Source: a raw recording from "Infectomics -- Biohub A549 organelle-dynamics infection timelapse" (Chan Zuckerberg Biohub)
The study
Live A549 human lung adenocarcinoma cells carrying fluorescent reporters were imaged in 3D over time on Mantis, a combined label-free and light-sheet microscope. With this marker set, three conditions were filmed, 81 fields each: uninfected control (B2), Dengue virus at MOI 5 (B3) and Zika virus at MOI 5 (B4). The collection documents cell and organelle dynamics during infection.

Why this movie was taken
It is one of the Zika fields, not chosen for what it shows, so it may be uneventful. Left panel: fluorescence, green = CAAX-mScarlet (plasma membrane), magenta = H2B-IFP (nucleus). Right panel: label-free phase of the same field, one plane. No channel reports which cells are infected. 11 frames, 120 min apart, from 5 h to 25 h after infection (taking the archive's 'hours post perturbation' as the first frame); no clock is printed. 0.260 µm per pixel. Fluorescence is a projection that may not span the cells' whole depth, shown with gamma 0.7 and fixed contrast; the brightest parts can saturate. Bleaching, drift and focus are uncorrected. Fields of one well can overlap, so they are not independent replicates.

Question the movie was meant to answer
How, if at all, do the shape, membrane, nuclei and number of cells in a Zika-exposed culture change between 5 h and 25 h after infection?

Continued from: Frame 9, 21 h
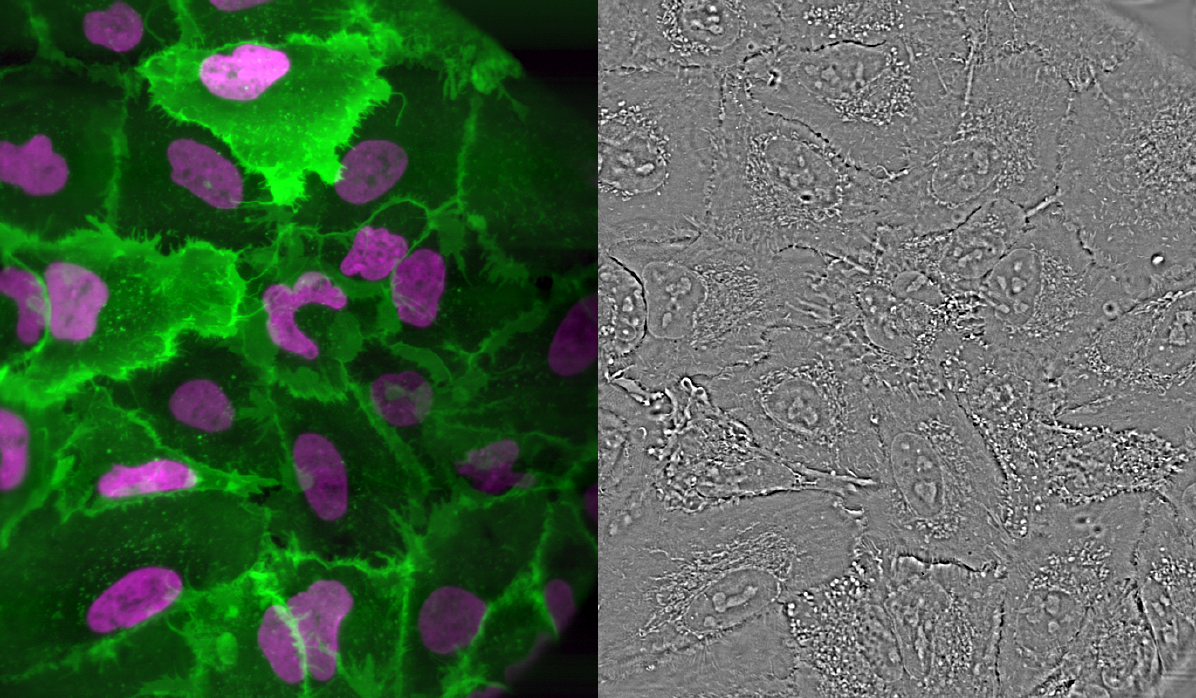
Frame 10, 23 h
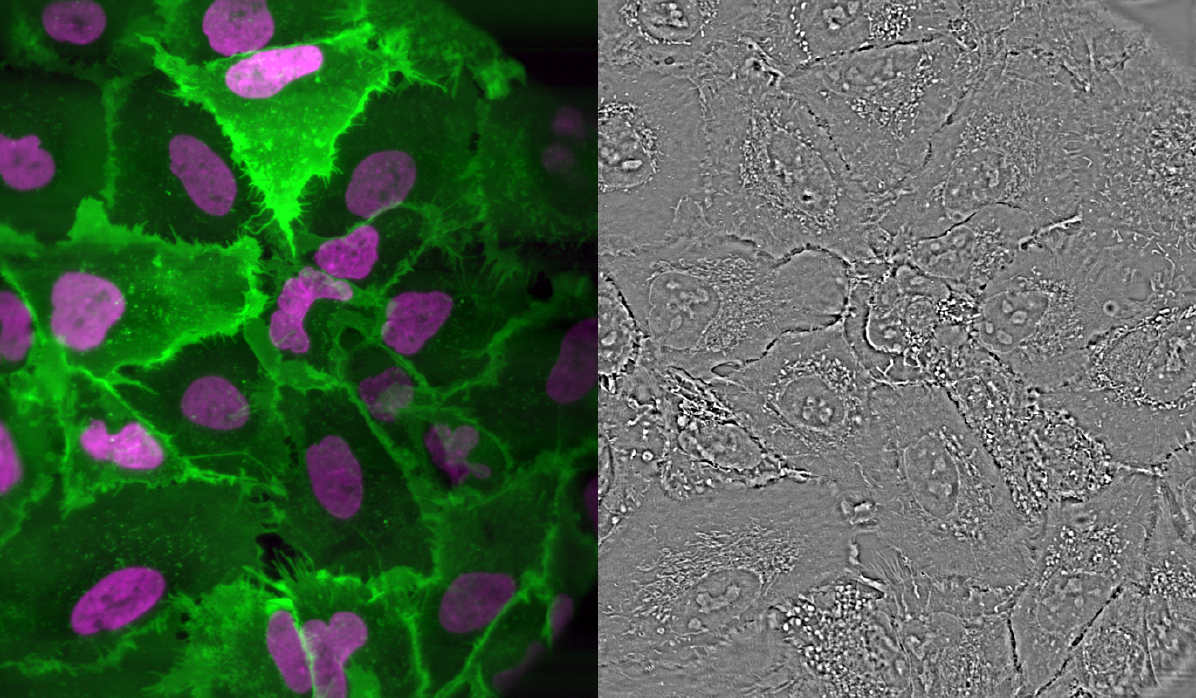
The sheet is still rearranging, and the small granular cell on the left seems to be recovering from its stalled respreading. Its refractile ruffles have subsided and it now fills a broader triangular area. It has withdrawn its rightward process, leaving thin retraction fibres. Its nucleus is shorter, wider and deeply notched, but not fragmented, so deformation remains likelier than apoptosis.

The 17–19 h daughters are now separating, from about 15 to 24 µm between nuclei, and the lobulated nucleus has become smoother. Crowding, or slow re-formation after mitosis, could explain its earlier shape. The horseshoe nucleus has opened into a thicker arch within a compact, granular cell, so its bend is not fixed. To its right, the two dim-nucleus granular cells have drawn in, and the rounder of their nuclei has lost about a fifth of its area since 21 h, which suggests contraction. The bright upper cell has extended its narrow tip about 13 µm again.

A small gap bordered by retraction fibres has opened above the lower cell, whose round granules look coarser. Lipid droplets, endolysosomes or early vacuolation are possible; phase cannot distinguish them or tie them to Zika. I see no clear mitosis or death.

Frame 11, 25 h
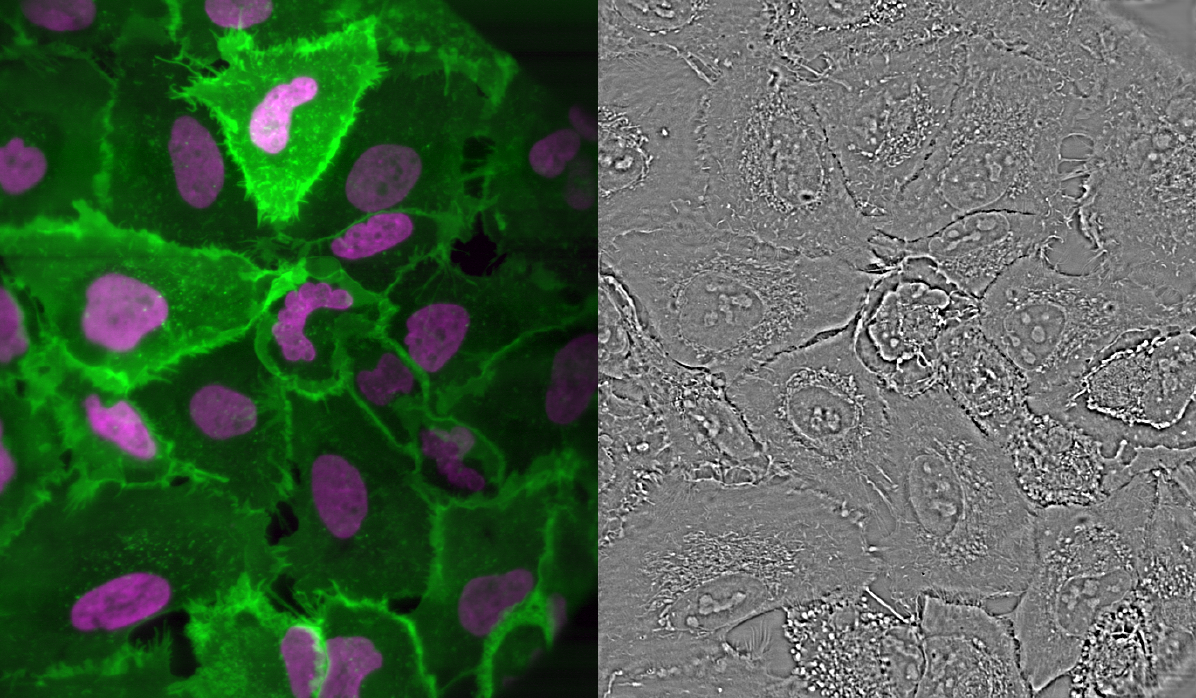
The cell with the horseshoe nucleus is contracting: a thick, refractile margin now surrounds it, and its nucleus has become more scalloped around a cytoplasmic pocket. Internal cytoskeletal forces probably deform it. In other work, Zika gathers ER into replication compartments beside the nucleus [PMC10754076], and such a mass might fill this pocket, but that is a guess; the nucleus has been misshapen since it appeared after the likely 13 h division. Its H2B remains continuous and not uniformly condensed, so apoptosis is not established.

The granular cells to its right are also drawing in: the rounder of their two dim nuclei has shrunk by almost a third since 21 h, while a flat neighbour's nucleus has not. The bright upper cell has retracted its narrow tip into a blunt front as its nucleus moved downward and bent. The 17–19 h daughters are now about 30 µm apart, and the formerly lobulated nucleus is a smooth oval, supporting transient deformation. On the left, the small cell is flatter, with clearer nucleoli. Near the right edge, three nuclei again share one broad territory without a visible border.

Small gaps have opened, and several compact cells toward the right and bottom look granular and refractile. This could be stress or an early cytopathic effect. Over 20 h, these cells kept moving, and divided until about 19 h, without clear death.

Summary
A549 cells hold a sheet together by adhering, crawling and dividing. CAAX-mScarlet reported their edges and H2B-IFP their chromatin. From 5 to 11 h, cells spread lamellae into open space and closed most gaps, withdrawing tails behind them. Division continued: compact daughters at 5 h had respread by 7 h, a large-nucleus cell probably divided between 5 and 7 h, a prometaphase cell at 7 h had probably divided by 9 h, and further mitoses or likely late-mitotic pairs appeared at 13, 15 and 17–19 h. Most daughters respread within about two hours, but one likely daughter of the 15 h mitosis stayed small and granular until about 23–25 h. I saw no clear mitosis from 21 h, although two-hour sampling can miss one. Cells kept rearranging, and one bright cell extended and withdrew its front repeatedly. By 25 h, several cells were compact, granular and refractile, small gaps had reopened, and one scalloped, arched nucleus lay in a contracting cell. I saw no definite death.

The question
The movie answers this only partly. Cells first became more confluent (5 to 11 h); later a minority contracted and became granular while most stayed flat (21 to 25 h). Membrane edges remained dynamic. Most nuclei stayed oval with distinct nucleoli, apart from mitoses and several deformed nuclei. The field held roughly 23 nuclei at 5 h and 26 at 25 h, including those cut by its edges; migration across the borders prevents a growth estimate. Uninfected fields also showed lobed nuclei, mitosis, gap closure and some granular cells, and a lower cell here was granular at 5 h, so none of these alone marks infection. The late contraction looks more distinctive: between 17 and 25 h the strongest local phase contrast rose in this field (46 to 60) and in two other Zika fields (50 to 74, 43 to 62; one also contained blebbing, fragmented cells at 25 h), but not in three uninfected fields (44 to 46, 50 to 47, 59 to 51). In other work, A549 cells infected with Zika at MOI 1 began to round at about 24 h [PMC9431523]. An early cytopathic effect is therefore plausible, but with one well per condition and no infection marker, no single cell's change can be assigned to Zika.

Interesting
1. *Horseshoe nucleus (19–25 h).* It probably descends from the 13 h division: both likely daughters re-formed misshapen nuclei at 15 h, one budded, one waisted, and the waisted one became the horseshoe. The dim nucleus already lobed at 5 h is a different cell. Its pocket could reflect faulty mitotic exit, cytoskeletal force, abnormal lamina or a viral compartment. The shape is certain, the cause is not. Test: image faster, then stain lamin, centrosome, tubulin and viral NS3 or dsRNA, against controls.

2. *Three nuclei in one territory (11–13 and 25 h).* One probably came from a compact cell that had its own membrane border until 9 h. It may have spread over or under its neighbour, or the cells may have fused; nuclei fading at different depths favour overlap, while the missing border favours multinucleation. Low to moderate confidence. Test: examine full-depth membrane stacks, image faster from 9 h, and compare frequency in uninfected wells.

3. *Uneven recovery after the 15 h mitosis.* Its two clumped H2B masses were unequal, and one likely daughter respread late. Chromosome missegregation or stress could explain this; the supposed sister lies close enough to the field edge to have moved in. Low confidence. Test: image every few minutes, measure daughter H2B, and stain for DNA damage, p53 and viral antigen.

